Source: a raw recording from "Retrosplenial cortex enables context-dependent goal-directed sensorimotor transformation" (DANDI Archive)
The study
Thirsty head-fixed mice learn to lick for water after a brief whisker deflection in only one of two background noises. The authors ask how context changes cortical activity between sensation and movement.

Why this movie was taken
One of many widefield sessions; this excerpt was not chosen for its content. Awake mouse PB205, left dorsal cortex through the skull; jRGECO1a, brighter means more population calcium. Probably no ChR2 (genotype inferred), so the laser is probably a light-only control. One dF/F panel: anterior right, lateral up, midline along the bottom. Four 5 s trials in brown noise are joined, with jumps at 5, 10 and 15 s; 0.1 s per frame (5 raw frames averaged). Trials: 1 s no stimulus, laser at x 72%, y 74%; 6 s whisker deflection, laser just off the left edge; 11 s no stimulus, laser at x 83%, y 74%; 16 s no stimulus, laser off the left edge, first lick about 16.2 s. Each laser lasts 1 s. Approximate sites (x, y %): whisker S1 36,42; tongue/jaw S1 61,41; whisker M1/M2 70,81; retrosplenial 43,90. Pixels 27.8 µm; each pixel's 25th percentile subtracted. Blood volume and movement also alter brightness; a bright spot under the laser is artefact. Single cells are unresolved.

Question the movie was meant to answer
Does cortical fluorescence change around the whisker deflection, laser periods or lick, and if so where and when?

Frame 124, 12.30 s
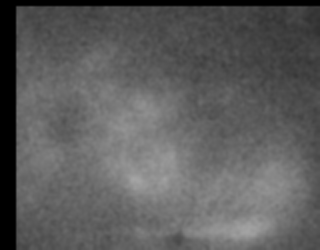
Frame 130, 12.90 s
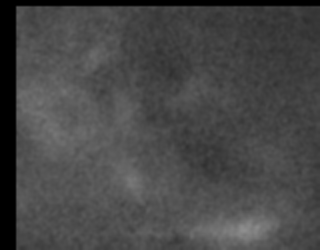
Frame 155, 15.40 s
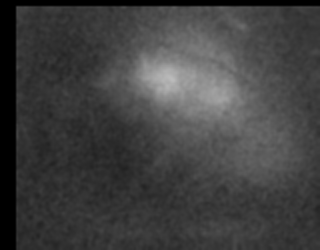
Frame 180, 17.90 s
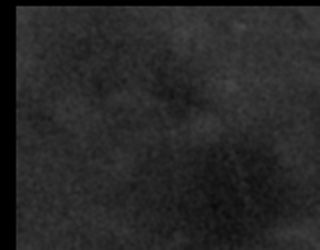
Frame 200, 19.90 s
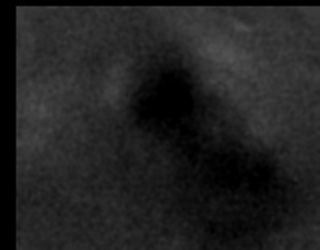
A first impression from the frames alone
The orofacial sensory-to-frontal network has a deep 'off' state that resembles a negative of its own burst. At 18.7 s, one continuous oblique territory from lateral S1 to frontal cortex lies far below its reference. It roughly overlaps the territory that bursts at 17.0 s, and it is dark again at 19.9 s. The notes record darkness at 19.0 s turning into a strong burst at 19.1 s. The 18.7 and 19.0 s dips follow no strong burst in the preceding half second. Established knowledge: blood-related darkening is generally slower than a 0.1 s reversal. Inference: linked sensory and motor areas may be silenced together, for example to hold back licking after the first lick. Spiking was not measured, and the 25th-percentile reference means darkness alone does not prove inhibition.

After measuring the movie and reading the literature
Mouth-area cortex dims together, often without licks
In six recordings from three awake mice, mouth-related sensory and frontal cortex not only brightened together but also dimmed together 32 times, 15 of them for no more than about 0.2 s and mostly in trials without a lick response, so this looks like ongoing up-and-down activity; firing and cause were not measured.

Two things cannot be tested here: whether neurons stop firing, and how much blood volume contributes. What is seen is dimming of calcium fluorescence.

The mouth-related cortex in this mouse does go dark as a unit. At 18.7 s, and more strongly at 19.0 s, an oblique band from lateral somatosensory cortex through tongue/jaw cortex to anterolateral motor cortex falls to the bottom of the display, while the left edge and retrosplenial cortex barely change. One frame later lateral S1 is at +6.2%. Depth is hidden: at 19.0 s nearly every pixel at three of four sites is clipped. Fine structure shows no jump, though the same measure detects joins and flicker.

Of five joint dips in this trial, only 19.0 s is a strict brief reversal, and 19.5 s spreads outside the network. 'Negative of its own burst' is partly right: overlap is three to four times chance at 18.7 and 19.0 s, but dips lean frontally. The per-pixel reference also favours this resemblance, because variable pixels fall furthest below it. Averaging to 0.1 s could alias faster rhythms; joining trials cannot explain dips in mid-trial.

The pattern is common. Six of six movies (three mice) contain joint dips: 32 events in 16 of 24 trials, 26 of 32 not shared by outside sites, 15 of 32 brief reversals. Joint-low frames number 53 in the network, 6 at outside sites and 14 in a posterior chain. With thresholds scaled to each site's spread, however, rec_16214071 shows no network specificity, and the same mouse's other movie has no brief reversal. When dips and bursts are chosen from frontal sites and compared only in posterior tissue, their maps still match in six of six movies (r 0.73-0.96, p 0.002-0.037), narrowly in this one. Three events lie in laser seconds of inferred silencing mice.

A brake on licking is not supported: dips occur in 14 of 20 no-lick and 2 of 4 lick trials. Lick trials did have more dips each (1.75 vs 1.25), mostly from this trial, so the idea is not excluded. Dips do not predict bursts. The indicator is fast enough; slow haemodynamics fit the 0.1 s reversals poorly (established knowledge), but could contribute to the 17 longer dips.

The simplest account is the trough of spontaneous activity linking sensory and motor mouth areas. The source analyses such correlations; the passages searched do not describe the dips. Nearest is whisker-evoked orofacial suppression, confirmed by spiking (PMC8285666); locally coordinated waking fluctuations are reviewed in PMC6331430. What is left as new is a spontaneous, single-trial version including lateral S1 and ALM.

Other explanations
1. Active braking after the first lick (reader's idea): about 8% for this trial. Same-lab precedent for cued suppression (PMC8285666). Against: dips in 14 of 20 no-lick trials and 2 of 4 lick trials. For: lick trials had more per trial, 1.75 vs 1.25 events (7/4 vs 25/20) and 3.75 vs 1.90 joint-low frames, mostly from this one trial; four lick trials cannot settle it, and 'no lick' means only no lick response.
2. Haemodynamic darkening: about 12% as main cause of the 18.7 and 19.0 s dips; about 50% as a contributor to 17.4-17.7 and 19.4-19.9 s, which follow bursts and reach whisker motor cortex and retrosplenial (-2.04, -1.45 at 19.5 s). 17 of 32 dips are not brief, so this rival stays open for them.
3. Tissue motion or illumination: under 4% in the main movie; fine structure was not tested in the others.
4. Rhythmic discharge or a licking/chewing rhythm aliased by 0.1 s frames: about 4%. No consistent spectral peak; above 5 Hz not excluded.
5. Reference and display: the per-pixel 25th-percentile subtraction cannot create a 0.1 s change, but the most variable pixels fall furthest below it, so dips look burst-shaped to some degree by construction.

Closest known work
Nearest: PMC8285666 (Esmaeili 2021; opened). Same: widefield red-indicator imaging in licking mice, rapid dimming across tongue/jaw S1 and M1, with falling spike rates in tjM1 and causal tests on licking. Differs: evoked by the whisker, averaged, in expert hit trials with a delay. Left as new: spontaneous single-trial dips that include lateral S1 and ALM (ALM was excited there) and occur in no-lick trials.
PMC6331430 (Cortical States of Wakefulness review; opened). Same: large slow fluctuations in quiet waking, locally regulated and correlated between linked somatosensory and motor areas. Differs: LFP and membrane potential, mainly whisker cortex.
PMC13313688 (source; opened): spontaneous orofacial correlation, no dips described in passages read.
PMC6422079 (opened): indicator kinetics only.
PMC12632314 (not opened; abstract): optogenetically induced ON/OFF periods in awake sensorimotor cortex.
PMC6086870 (not opened; title and opening only): awake voltage imaging of somatosensory responses.

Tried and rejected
Rebound rule (dip predicts burst): rejected. Peak network value within 0.3 s after dips is lower than average in every movie (main 0.38 vs 1.57%); 19.0 to 19.1 s is an exception.
Exact negative: rejected as stated. Trial-4 dip-only principal map vs burst map r = 0.20 (0.83 for 17.3-18.9 s); principal map vs trials 1-3 r = -0.49.
First map test: partly circular; replaced by the outside-selection test.
Always brief: rejected, 15 of 32. Always network-only: rejected, 26 of 32; rec_16214071 not specific with scaled thresholds.
Lick dependence: not supported but not excluded (2 of 4 vs 14 of 20 trials).
Laser after-effect as sole cause: rejected, joint dips occur in the pre-laser second.
Not testable: true depth (clipped), haemodynamic correction, jaw video, 50 Hz raw frames, units.

